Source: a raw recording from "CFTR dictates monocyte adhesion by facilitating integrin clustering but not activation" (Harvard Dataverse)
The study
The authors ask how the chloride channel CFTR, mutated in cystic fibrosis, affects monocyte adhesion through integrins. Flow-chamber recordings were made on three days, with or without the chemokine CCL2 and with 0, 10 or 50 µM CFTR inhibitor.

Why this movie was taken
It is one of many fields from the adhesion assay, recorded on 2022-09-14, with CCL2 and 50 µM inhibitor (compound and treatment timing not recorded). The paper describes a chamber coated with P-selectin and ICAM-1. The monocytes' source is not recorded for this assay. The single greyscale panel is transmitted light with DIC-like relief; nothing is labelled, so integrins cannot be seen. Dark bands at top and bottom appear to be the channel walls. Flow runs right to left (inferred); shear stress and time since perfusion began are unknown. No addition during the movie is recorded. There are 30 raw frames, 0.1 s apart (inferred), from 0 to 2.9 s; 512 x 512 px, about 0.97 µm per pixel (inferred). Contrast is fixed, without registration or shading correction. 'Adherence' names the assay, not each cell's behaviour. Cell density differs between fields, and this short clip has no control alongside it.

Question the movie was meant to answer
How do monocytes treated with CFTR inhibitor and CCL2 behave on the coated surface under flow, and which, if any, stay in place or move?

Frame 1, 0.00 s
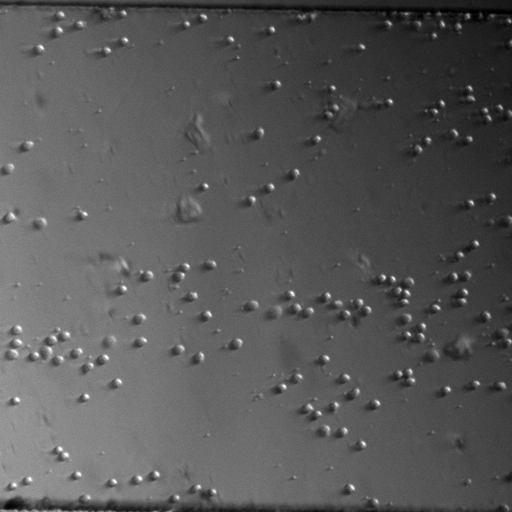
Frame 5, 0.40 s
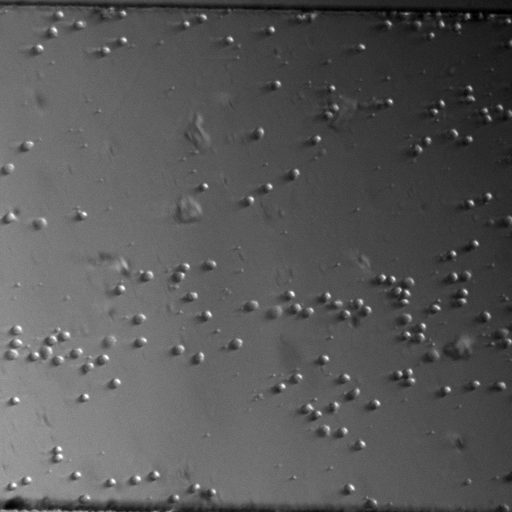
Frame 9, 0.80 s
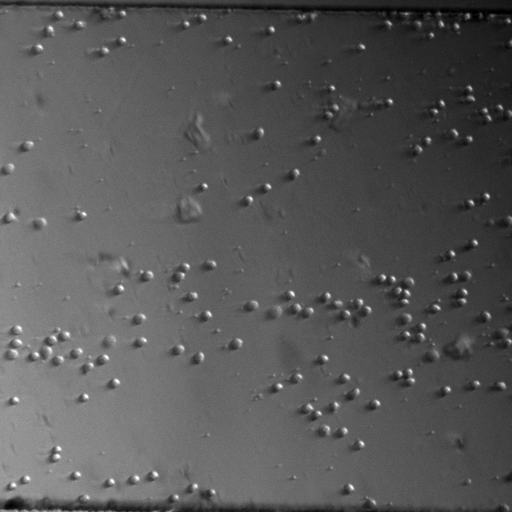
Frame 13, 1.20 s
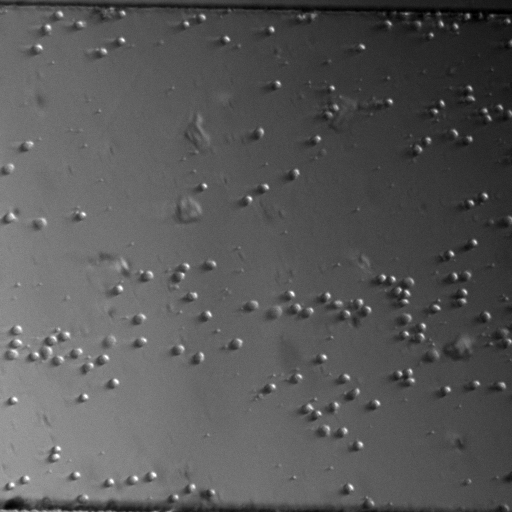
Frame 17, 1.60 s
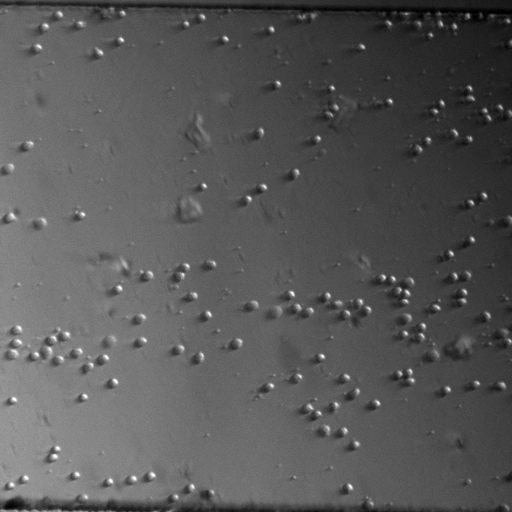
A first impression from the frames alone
Two rollers slow sharply where they meet small floor-bound particles. Seen: the mid-channel cell makes most of its travel, including a slip of about 5 um in the first 0.1 s, before 0.9 s, then creeps beside small particles. The lower cell covers about 12 um by 1.6 s, then only about 2 um. The particles themselves stay put. Inference: they may be obstacles, residue or platelets. Established: activated platelets expose P-selectin, so a platelet on the floor could be a strong local braking site for a monocyte. Integrin engagement that happened to occur there would look the same.

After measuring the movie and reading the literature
Two rolling monocytes brake near floor specks
Two of 22 moving immune cells lurch forward and then slow to a creep close to tiny specks on the chamber floor, but across four movies only 6 of 40 such brakes were near a detected speck, no more than chance would clearly give, so ordinary jerky rolling is the likelier cause.

A monocyte rolling on P-selectin is held by a few bonds and membrane tethers. When one lets go, flow carries it forward until others hold. The first reader saw two cells jump and slow, noticed specks nearby, and suggested that the specks brake them.

The test that this needs first: do brakes fall at specks more often than elsewhere? Over this movie and three with a usable speck map, 6 of 40 brakes lay within 11 px of a detected speck, against 4.4 for shifted maps (p 0.26) and 5.9 for other moments on the same tracks (p 0.63). Without the two cells that prompted the idea it is 4 of 38 against 4.0. The identity of the specks, beta2-integrin blockade and platelet depletion cannot be tested here.

What is seen is sound. The upstream cell moves 5.1 px in 0.1 s and 8.8 of its 12.1 px by 1.0 s, then creeps; the lower cell covers 12.4 px by 1.6 s, then 2.3 px. Stationary cells' median step sd is 0.023 px. These are raw frames from one focal plane, without projection, so drift or averaging did not make the slowing. The 3 s excerpt matters more: one cell enters on its fastest step, so a slowdown had to follow, and picking two striking cells favours coincidence. DIC halos can also create false specks and shift the apparent cell centre.

Evidence for the specks: these are the two fastest slips of 22 movers and both stop nearby. Most map comparisons lean slightly above chance, reaching p 0.06 with a different assumed body centre and p 0.04 in field 8 at 14 px, where by eye at least some marks sit on cell edges. Speeds near detected specks were lower in all six movies, in a map that slow cells' own halos contaminate. Against: the first cell launches over one speck; the second brakes 10.5-12 px from one to its side; 4 of 6 main-movie brakes have none within 11 px. A modest, even twofold, effect is not excluded.

The likelier cause, inferred, is ordinary stop-and-go rolling. The nearest opened paper, PMC4928115, shows tether breaks giving micro-jumps in neutrophils on P-selectin; PMC2787012 reproduces stop-and-go motion in simulated beads. Speck-dependent braking would be new, but is not shown. The source paper could not be opened; the record is silent.

A decisive test: map specks before perfusion, then compare braking at specks with matched empty floor in the 60 s rolling recordings, with CD41 staining.

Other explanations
1. Specks as adhesive braking sites (platelets or residue with P-selectin), about 10%. For: 2 of 2 named cells stop near specks; the leanings above. Against: 34 of 40 brakes have no detected speck within 11 px; own-track controls show no clear excess; A launches over a speck. Speck identity not testable.
2. Specks as mechanical obstacles, about 3%. Against: A creeps on to within about 4 px of its specks, and B's is lateral. Contact with the floor cannot be resolved.
3. Integrin engagement that happens to occur there, about 5%. Not testable, as nothing is labelled. Against full arrest: both cells still creep at about 1.5 px/s.
4. Artefact or flow change as the cause of the slowing, about 2%. Against: stationary cells do not jump together, and the movers' mean first step is only mildly raised (-0.58, then -0.42 px; overall -0.34).

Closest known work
PMC4928115 (opened), the nearest: mouse neutrophils rolling on P-selectin; breaking a tether gives a micro-jump, 1.7 times the following step (n = 22), and several breaks within about 0.5 s give a very large jump. Same: jump then slowing on P-selectin. Differs: neutrophils with labelled tethers at 10 dyn/cm2; here unlabelled monocytes with ICAM-1, shear unknown.
PMC2787012 (opened): simulations recreate jerky stop-and-go motion of P-selectin/PSGL-1 microbeads without invoking floor particles in the passages read. Differs: beads, not cells.
PMC3656870 (opened): AFM of THP-1 monocytes on VCAM-1; tethers proposed as quantal units of arrest. Differs: another ligand; no rolling tracks in the passages read.
PMC6746844 (abstract only): platelet P-selectin acts on monocytes, but not as local braking.
What would be left as new: braking that depends on floor specks. I found no paper testing it, and these movies do not show it.

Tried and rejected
Speck maps: the first picked up DIC halo edges; a check masked a halo around each cell. Even so, false marks remain (field 8), and specks hidden under cells or halos are missed, so counts are approximate.
Results against my reading, kept in view: pooled over all six movies, 36 of 143 vs 30.2 (p 0.13) at 11 px and 53 of 143 vs 44.0 (p 0.06) at 14 px, but 21 vs 22.1 (p 0.64) at 9 px. These include two dense movies with ghosts that move with cells. No-CCL2 + inhibitor field 5 alone gave p 0.03 in a check, 0.09 in a check. Field 8 gave p 0.04 at 14 px.
Speed was lower within 11 px of a detected speck in all six movies (main: 2.6 vs 4.1 at 11-20 and 3.4 px/s beyond 20); set aside because slow cells' halos can be counted as specks, but not re-measured with the cleaner map.
Contact entries in the four usable movies: 8 of 14 slowed (3/4, 1/5, 3/4, 1/1), too few to decide; in main, mean 6.5 to 3.4 px/s over 4 entries.
The brake detector recovers A and B, so it finds the claimed kind of event.

